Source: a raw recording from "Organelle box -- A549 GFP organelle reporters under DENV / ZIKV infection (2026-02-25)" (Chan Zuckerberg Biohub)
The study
Live A549 human lung adenocarcinoma cells, each well carrying one GFP-tagged organelle marker (EDC4, MAP1LC3B, NCLN, ATP1B3 or GOLGA2), were imaged in 3D every 6 h on a spinning-disk confocal in two uninfected wells, a Dengue-infected well and a Zika-infected well.

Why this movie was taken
It is one of 9 Zika fields with this marker, all from one well, in a collection for comparing organelle reporters with and without virus; it was not chosen for what it shows. Left: GFP-tagged MAP1LC3B, a marker for autophagosomes. Right: label-free phase of the same field, one plane, reconstructed from brightfield. Four frames, at 0, 6, 12 and 18 h after the first; filming began a few hours after virus was added, dose not given. Scale 0.352 µm per pixel. GFP is a maximum projection that may miss part of the cells' depth, shown at gamma 0.7 with fixed contrast; the brightest parts can saturate. No channel reports which cells are infected. Bleaching, drift and focus are uncorrected, and cells can move, divide or detach unseen between frames.

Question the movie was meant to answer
Do the level and distribution of the MAP1LC3B reporter, and the number and appearance of the cells, change over 18 h in a Zika-infected well, and if so how?

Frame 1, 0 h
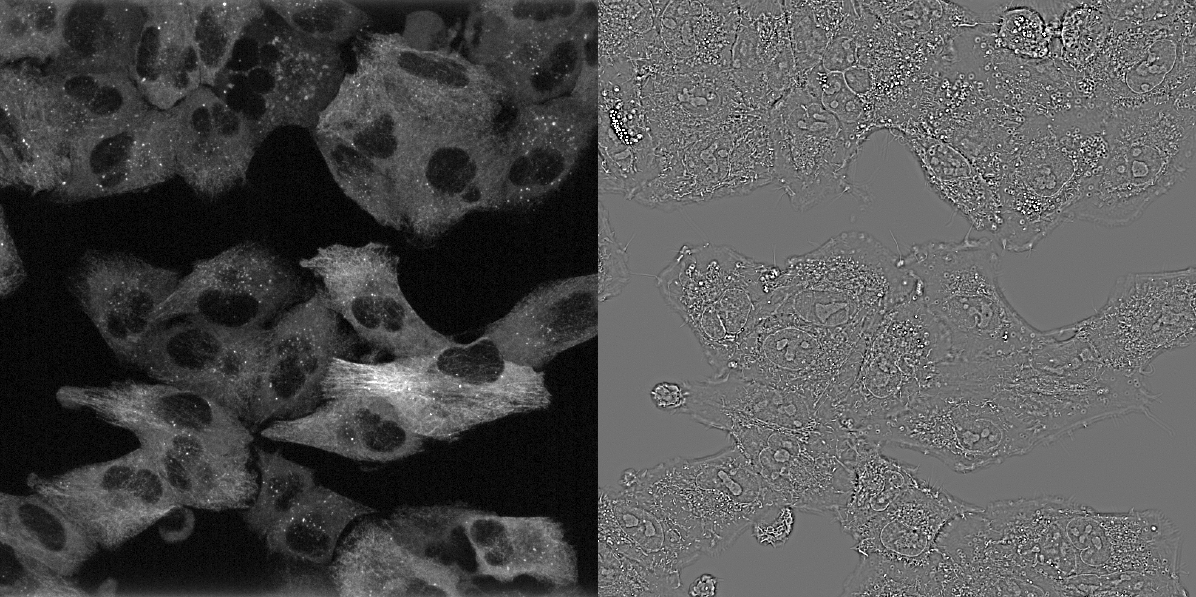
These A549 lung epithelial cells carry a reporter for autophagy, the pathway that encloses cytoplasm in double-membraned autophagosomes and delivers it to lysosomes. MAP1LC3B is normally mostly soluble; when autophagy starts, it is conjugated to phosphatidylethanolamine on the growing membrane, so a diffuse pool becomes puncta. Puncta count reflects formation minus lysosomal clearance, so it does not measure flux by itself. Zika replicates on remodelled ER membranes, and in other cells it has been reported to alter autophagy and eventually kill the host. The experiment asks whether either shows here.

A few hours after virus addition, most cells look healthy: they are spread in islands separated by open substrate, with clear nuclei, nucleoli and granular cytoplasm in phase. A few are rounded, either dividing or dying. Most of the reporter is cytoplasmic and largely excluded from nuclei, with scattered small puncta, often perinuclear, that suggest basal autophagy. Expression varies widely between neighbours. The brightest cells show fine, aligned fibres rather than more puncta, probably LC3B bound to microtubules, as its name (microtubule-associated protein 1 light chain 3) implies. Several nuclei are lobed or clustered, which is common in this cancer line. Nothing yet distinguishes infected cells from uninfected ones.

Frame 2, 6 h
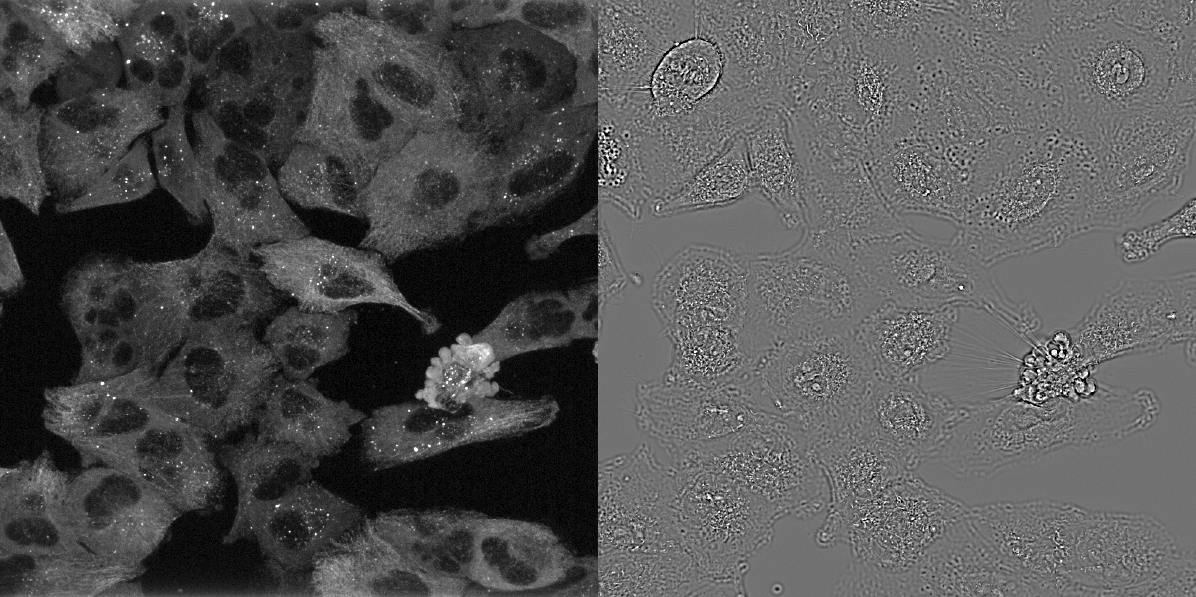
One cell has entered violent blebbing, most likely apoptosis: its cortex contracts and pushes out rounded blebs, while fine retraction fibres still mark the area it once covered. Its blebs remain full of GFP, so the membrane has probably not ruptured. Their brightness may largely reflect cytoplasm piled up in a thicker cell, but the bright puncta in its centre suggest that autophagosomes or autolysosomes had accumulated. It lies where the brightest fibre-rich cell was, and may be that cell, though 6 h is too long to trace it with certainty.

Another rounded cell, in the upper island, is probably dividing. It is smooth and refractile on retraction fibres, and its reporter fills the whole body evenly with no nuclear shadow and hardly any puncta, as expected once the nuclear envelope breaks down and autophagosome formation is repressed (PMC7138195). Rounding here is therefore not always death.

Elsewhere the cells remain spread and have migrated, bringing the upper and lower islands into contact. Several, including the blebbing cell's neighbour, now hold larger, brighter puncta, while their diffuse reporter persists. More autophagosome formation, slower lysosomal clearance or reporter aggregation could each cause this; a focus difference may contribute. One death does not establish a Zika effect.

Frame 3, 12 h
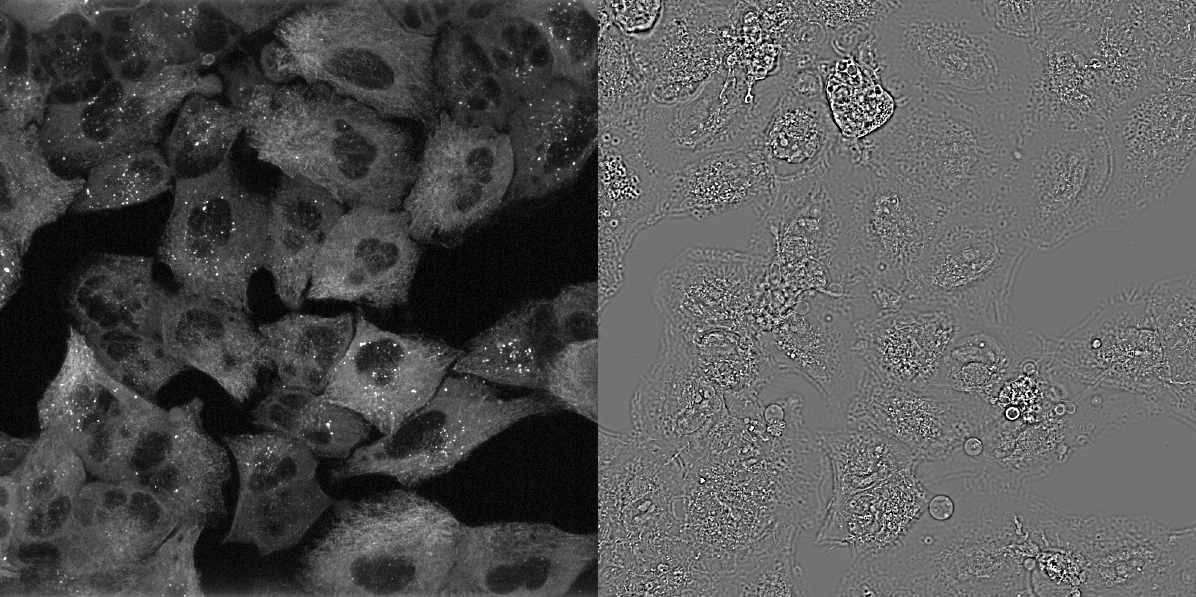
The dying cell has finished its collapse: its GFP-filled blebs are gone, and phase shows a refractile clump with rounded vesicles about where it lay. The clump has little matching GFP, so the corpse probably ruptured and leaked its reporter, as apoptotic cells do when they are not cleared, though remains lying above the imaged depth would also look dark. Living neighbours have spread into the vacated ground and now meet there.

Injury has also appeared elsewhere. In the upper island a body about the size of a contracted cell is strongly refractile and packed with rounded, vacuole-like inclusions, with no equally bright reporter beneath it, and smaller refractile, GFP-poor clumps lie on or among the islands. Further deaths are likely, though drifting debris could account for some clumps. Zika has been linked to vacuolating, paraptosis-like death in other cells (PMC7508361), but nothing here identifies the pathway. Most cells remain spread and attached.

Autophagic structures look more prominent in some survivors, most densely around the corpse. The cell to its right, which had few puncta, now holds a bright juxtanuclear cluster, where autophagosomes typically travel along microtubules to meet lysosomes. Other cells keep fibrous or diffuse reporter with few puncta, so the response is uneven. Patchy infection could explain that, but so could uneven expression or stress from nearby death.

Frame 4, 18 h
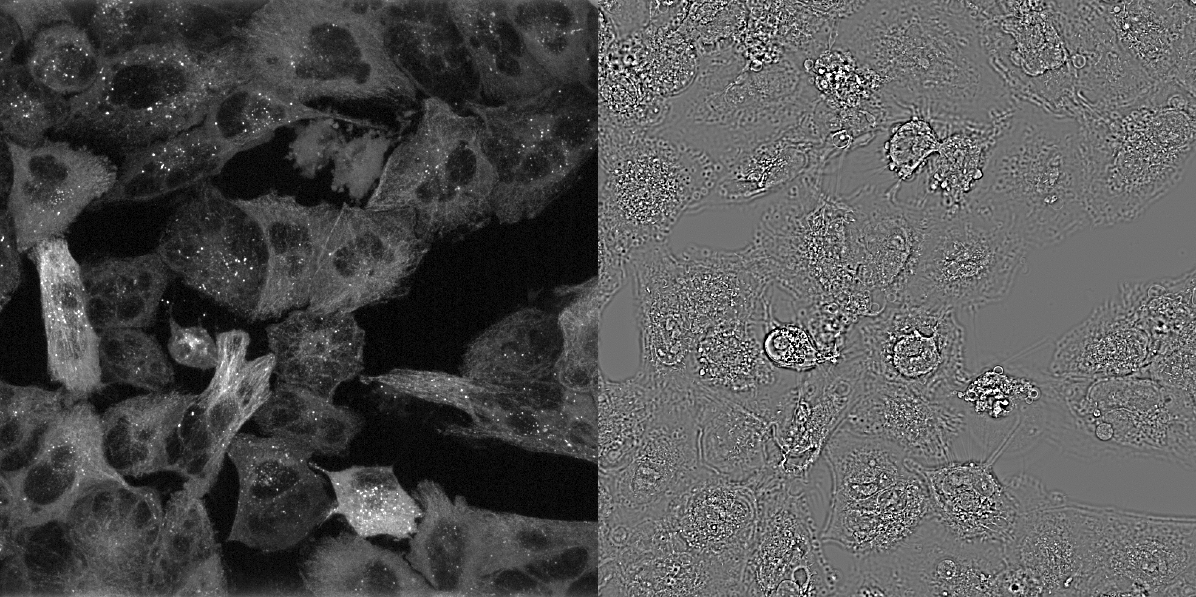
More cells are losing adhesion and contracting, so injury is spreading, though most stay attached. In the upper island, where the vacuole-filled body lay, a shrunken refractile clump now remains, probably a second corpse. Beside bare ground nearby, two blebbing masses are joined by a narrow waist. Their reporter is diffuse, with no clear nucleus, fibres or puncta. This could be a dying cell breaking up, but a cell in late cytokinesis, with bubbling poles and daughters not yet respread, would look much the same; the retained GFP argues against rupture. In the lower island, another cell has shrunk around a bright reporter core with thin retraction fibres; apoptosis is likely, and crowding of cytoplasm would itself brighten the core.

Several other cells have become narrow, with dense, aligned LC3B fibres, probably microtubule-bound reporter compacted as they contract or migrate. Neighbours have withdrawn from the old corpse, and a compact, bright, puncta-rich cell trails a fibre toward it. It is probably one of the brighter cells that had bordered the corpse; the cell with the juxtanuclear cluster was much dimmer and lay about 70 µm from this spot.

Puncta persist in many survivors but do not rise uniformly, so LC3B changes mainly cell by cell. Accumulating damage fits Zika cytopathicity, and uninfected fields show no similar build-up of refractile remains over the same hours. With one well per condition and no infection marker, other well-to-well stress remains possible.

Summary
MAP1LC3B shuttles between a soluble pool and lipid-bound autophagosome membranes, which lysosomes normally clear. At 0 h the A549 cells were mostly spread, with diffuse or fibrous reporter and scattered puncta, consistent with basal autophagy. By 6 h the islands had migrated into contact, several cells held brighter puncta, one cell was blebbing, probably in apoptosis, and another was rounded and probably dividing. By 12 h the GFP-filled blebs had gone, a refractile, GFP-poor clump lay near that site, and neighbours had spread into the vacated ground. A second, vacuole-filled refractile body appeared in the upper island, and puncta were prominent in some survivors, including a juxtanuclear cluster beside the first corpse. By 18 h that second body was a shrunken clump, a two-lobed blebbing cell nearby was either dying or finishing division, another cell had rounded around a bright core, and others had narrowed around dense LC3B fibres. Most cells remained attached. Puncta reflect formation minus clearance, so their increase does not show whether autophagic flux rose or lysosomal degradation slowed.

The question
Partly answered. Reporter distribution changed: bright puncta rose from about 39 to 58, 70 and 76 per 10,000 µm² of cells at 0, 6, 12 and 18 h, unevenly between cells. Without the blebbing cell at 6 h and the two contracted cells at 18 h, the values were 39, 50, 70 and 67, so the rise levelled off after 12 h. Faint puncta hardly changed, and the mean reporter level stayed level. Two other Zika fields also gained bright puncta (83 to 117 and 68 to 100). Three uninfected fields showed no net gain (99 to 93, 50 to 48 and 91 to 76), but one almost doubled by 12 h before falling back, and this field's final density lies within their range. The puncta change is therefore suggestive at most.

Cell appearance gives the clearer contrast. Strongly refractile material, mainly contracted cells and clumps, grew from about 0.7% to 4.5% of this field and also increased in both other Zika fields, while it fell in all three uninfected ones; a focus change in this field may add to its rise. Cell number showed no obvious collapse: cell cover went from 63% to 73% by 6 h and then stayed near 75%, though cover and migration prevent a reliable count. The damage is associated with the Zika well, but one well per condition and no infection marker mean it cannot be assigned to infected cells or firmly to the virus. In one study, wild-type A549 cells given a low Zika dose kept their confluency for 6 days (PMC7349056), so dose, strain and cell stock matter.

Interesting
1. LC3B forms dense, aligned fibres in narrow cells at 18 h, resembling those in the bright cell at 0 h. Uninfected fields contain similar cells, so this is probably microtubule binding or bundling, perhaps favoured by high expression, rather than a response to virus; confidence is moderate. Co-label tubulin, depolymerise it with nocodazole, and compare a lipidation-deficient LC3B (G120A).

2. Bright puncta were two to four times denser within about 35 µm of the dying cell at 6 and 12 h than farther away, and a puncta-rich cell lay nearby at 18 h. At 6 h the blebbing cell's own puncta contribute. Dying cells might trigger autophagy or LC3-associated phagocytosis in neighbours; confidence is low, since this is one corpse, expression or infection could explain it, and engulfment was not seen. Label corpses and lysosomes, image every few minutes, and test ATG16L1 mutants that separate the two pathways.

3. Many cells have lobed or multiple nuclei throughout, and uninfected fields contain them too. This is probably a property of the line, from failed division or nuclear deformation; confidence is high in the appearance and low in the cause. Label DNA and lamin, follow divisions, and count lobed nuclei in every well to test whether infection adds to them.

